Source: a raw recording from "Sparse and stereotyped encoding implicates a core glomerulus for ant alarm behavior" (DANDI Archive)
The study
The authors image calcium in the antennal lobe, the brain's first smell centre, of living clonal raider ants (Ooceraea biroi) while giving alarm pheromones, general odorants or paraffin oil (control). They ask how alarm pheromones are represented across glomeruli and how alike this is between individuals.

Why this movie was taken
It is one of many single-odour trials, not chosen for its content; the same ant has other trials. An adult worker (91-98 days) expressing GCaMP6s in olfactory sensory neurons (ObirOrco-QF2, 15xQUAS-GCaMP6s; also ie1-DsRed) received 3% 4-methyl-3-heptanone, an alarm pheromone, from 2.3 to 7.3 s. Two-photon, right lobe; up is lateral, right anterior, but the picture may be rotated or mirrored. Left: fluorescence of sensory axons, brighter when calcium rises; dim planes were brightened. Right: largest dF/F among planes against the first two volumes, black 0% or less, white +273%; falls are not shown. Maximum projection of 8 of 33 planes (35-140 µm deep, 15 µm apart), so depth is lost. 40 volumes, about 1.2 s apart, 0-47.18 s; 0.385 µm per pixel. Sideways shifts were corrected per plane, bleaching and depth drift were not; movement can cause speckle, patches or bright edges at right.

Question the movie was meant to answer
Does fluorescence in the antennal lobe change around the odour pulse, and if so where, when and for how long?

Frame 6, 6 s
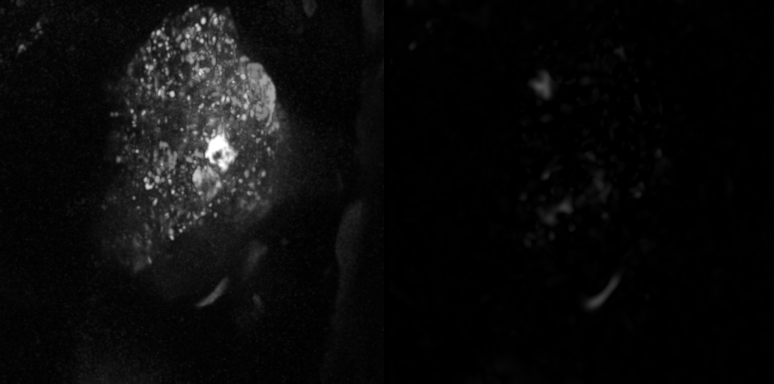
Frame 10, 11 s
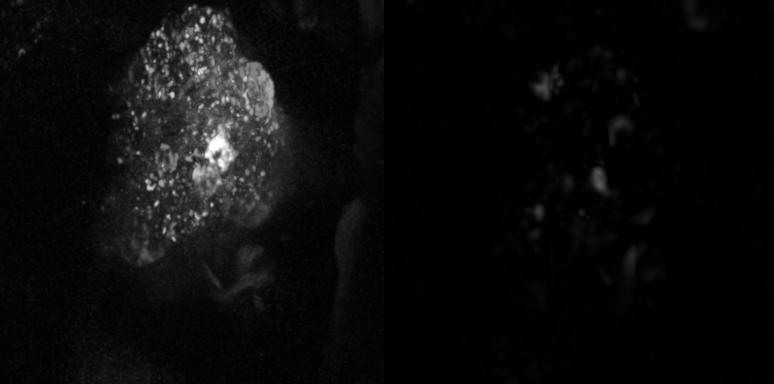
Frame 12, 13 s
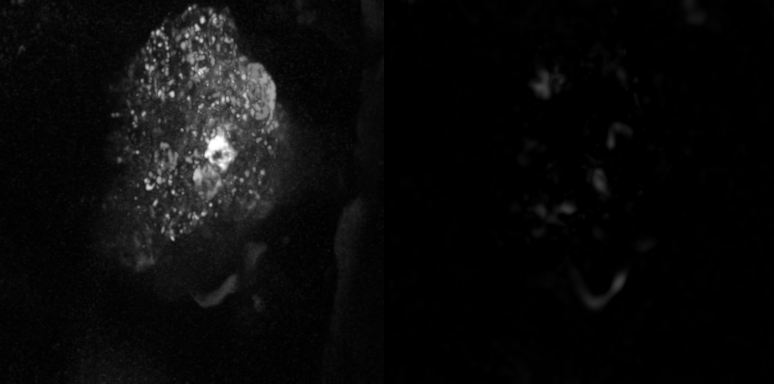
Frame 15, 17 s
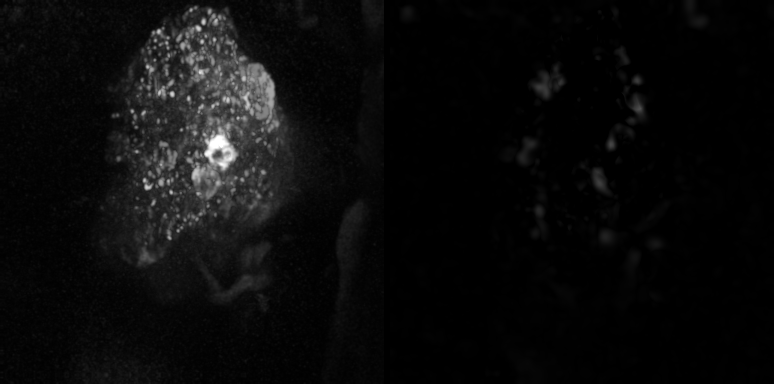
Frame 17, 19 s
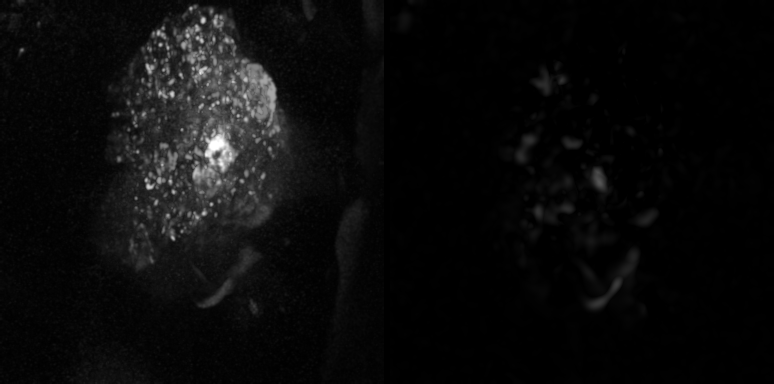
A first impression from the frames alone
A single glomerulus-sized patch rises during the pheromone pulse and takes over 30 s to return to rest. Seen: the patch is absent at 3.6 s and clear at 4.8 s. It keeps its outline through several tissue states, peaks as the pulse ends, and fades to near rest by about 39 s. Known: GCaMP6s decays over a second or a few seconds, so indicator kinetics alone should not give this tail. Inference: one or a few sensory neuron types are recruited, with prolonged firing, lingering odour or slow calcium clearance. A long tail at the first relay could keep an alarm signal available after the pulse.

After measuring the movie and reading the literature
Ant smell-centre spot fades slowly after alarm pheromone
In one recording of a living ant, a small spot in the brain's first smell centre brightens during a 5-second alarm-pheromone puff and takes about 30 seconds to fade; the spot recurs in 4 of 5 other recordings, but its fading time varies and the cause is untested.

Untested first: nobody measured odour at the antenna here, no paraffin trial was available, and 3D or DsRed correction cannot be done on this projection. So the cause of the slow fade is open.

What is seen is solid for the rise. When the ant is given 4-methyl-3-heptanone, a patch of about 40 µm2 at the posterior-lateral side of the lobe goes from 2% to 42% between two volumes and peaks at 56% as the pulse ends. Masks placed elsewhere in the lobe reach at most 23%. The outline is fixed, the surround nearly flat, and the raw panel agrees. A patch at this position returns in 4 of 5 other movies: both repeats in this ant and two of three other ants.

The fade is also seen: 36% at 18 s, 20% at 24 s, 3% at 39 s. It is less secure. A tissue jolt coincides with a step downward. Late values lie between the 95th and 99th percentiles of other places at 24-35 s, and below the 95th after that. Two unrelated patches appear after the pulse and last as long. The display takes the maximum of planes and hides falls, which lifts late values; it could stretch the tail but would hardly create the rise.

Is the tail special to this glomerulus? Mixed. In a second trial of this ant the patch keeps 50% of its peak while the strongest, brighter patch keeps 3%; in another ant 81% against 34%, with clipping. In the main movie the patch keeps 15%, less than its strongest neighbour (33%). At 12% it keeps only 16%, and in no movie is it the slowest of all early maxima. I therefore put lingering odour at 45% and slow physiology at 30%. Indicator kinetics alone remain unlikely, as the reader said. That the tail keeps an alarm signal available is speculation; no behaviour or downstream activity was recorded.

Few, stereotyped glomeruli is the headline of the source study, whose text is not open. The nearest paper that I opened, PMC11265976, plots alarm responses of identified glomeruli over the same 40 volumes and reports a slower decline in PGb for 3-hexanone in old ants. Fly sensory axons also give prolonged post-odour signals, and ant projection neurons return over seconds. What remains new is the length of one patch's return, variable between trials: a new case of a known kind, of low to modest interest.

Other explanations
1. Lingering odour at the antenna or tubing: about 45%, not excluded. For: volatile over oil in a vial, no odour measurement in the Methods passages I read of the laboratory's later paper, slow tails with two ketones. Against: strong patches in the same trials fall to 3-5% of peak, though lower sensitivity would do the same.
2. Slow physiology of this neuron type: about 30%. For: 0.50 v 0.03 in rec_16002429, where the faster patch is the brighter, so peak size alone does not set the tail. Against: the same ant gives a short dF/F tail at 12% (half 13.3 s, ratio 0.16), and the main-movie patch is not slower than its neighbours.
3. Movement, depth drift or projection distorting the tail: about 20% as main cause of its length, about 3% for making the rise. For: step at the jolt; unrelated slow patches.
4. GCaMP6s kinetics alone: under 5%. This rests on general knowledge of the indicator and on faster patches elsewhere, none of which is faster than tau 11-13 s; I found no measurement of it in these axons.
5. Airflow or solvent: about 5% for the rise, not testable here. The sister study rerouted air and confirmed a constant baseline with paraffin oil.

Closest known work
Nearest: PMC11265976 (opened). Same species, line, odorant and method: sparse alarm responses in six identified glomeruli plotted over time, and 3-hexanone responses in PGb that decline more slowly in old ants. What is left as new: only the length of this patch's return with 4-methyl-3-heptanone at 3%, which I did not find described in the text read and which its plots may already show.

PMC5960692 (opened): Drosophila receptor-neuron axons show responses outlasting a 10 s odour (prolonged category, median 27%), with photoionisation-checked pulses. Same kind of event; other species and odours, and most positive responses reached baseline within 20 s.

PMC2841603 (opened): Camponotus fellah projection neurons return over several seconds, some with a prolonged tonic part. Second-order cells, 1 s pulse.

PMC4177743 (opened): wild-type fly cVA neurons halve firing in about 1 s, snmp1 mutants barely decline in 20 s. A possible mechanism class, with no evidence here.

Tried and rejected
Sideways drift and noise as cause of the rise: rejected. Bleaching as cause of the tail: it would shorten it; ring or lobe normalisation lengthens tau to 23-25 s. But those ratios stay raised to the end, so they may also reflect uneven bleaching or depth drift.

My first version leaned on three chosen pairs of patches to say that decay is glomerulus-specific. An unselected list of all early maxima did not bear this out generally, and I withdrew it.

Against or unusable: clipped frames, 27 in rec_15996918 and 23 in rec_15992067; tau 83-100 s with large errors in the normalised 12% trial; registration between same-ant trials only 0.79-0.80, so depth may differ; only 2 clean late frames in rec_15992067.

Processing: the right panel takes the largest dF/F among 8 planes and hides falls. This biases late values upward and can merge patches at different depths or add slow drift to a tail. A sharp, fixed patch rising at one volume and also seen at left is unlikely to be made this way. The excerpt of 8 of 33 planes may miss other glomeruli and cannot show 'single'.

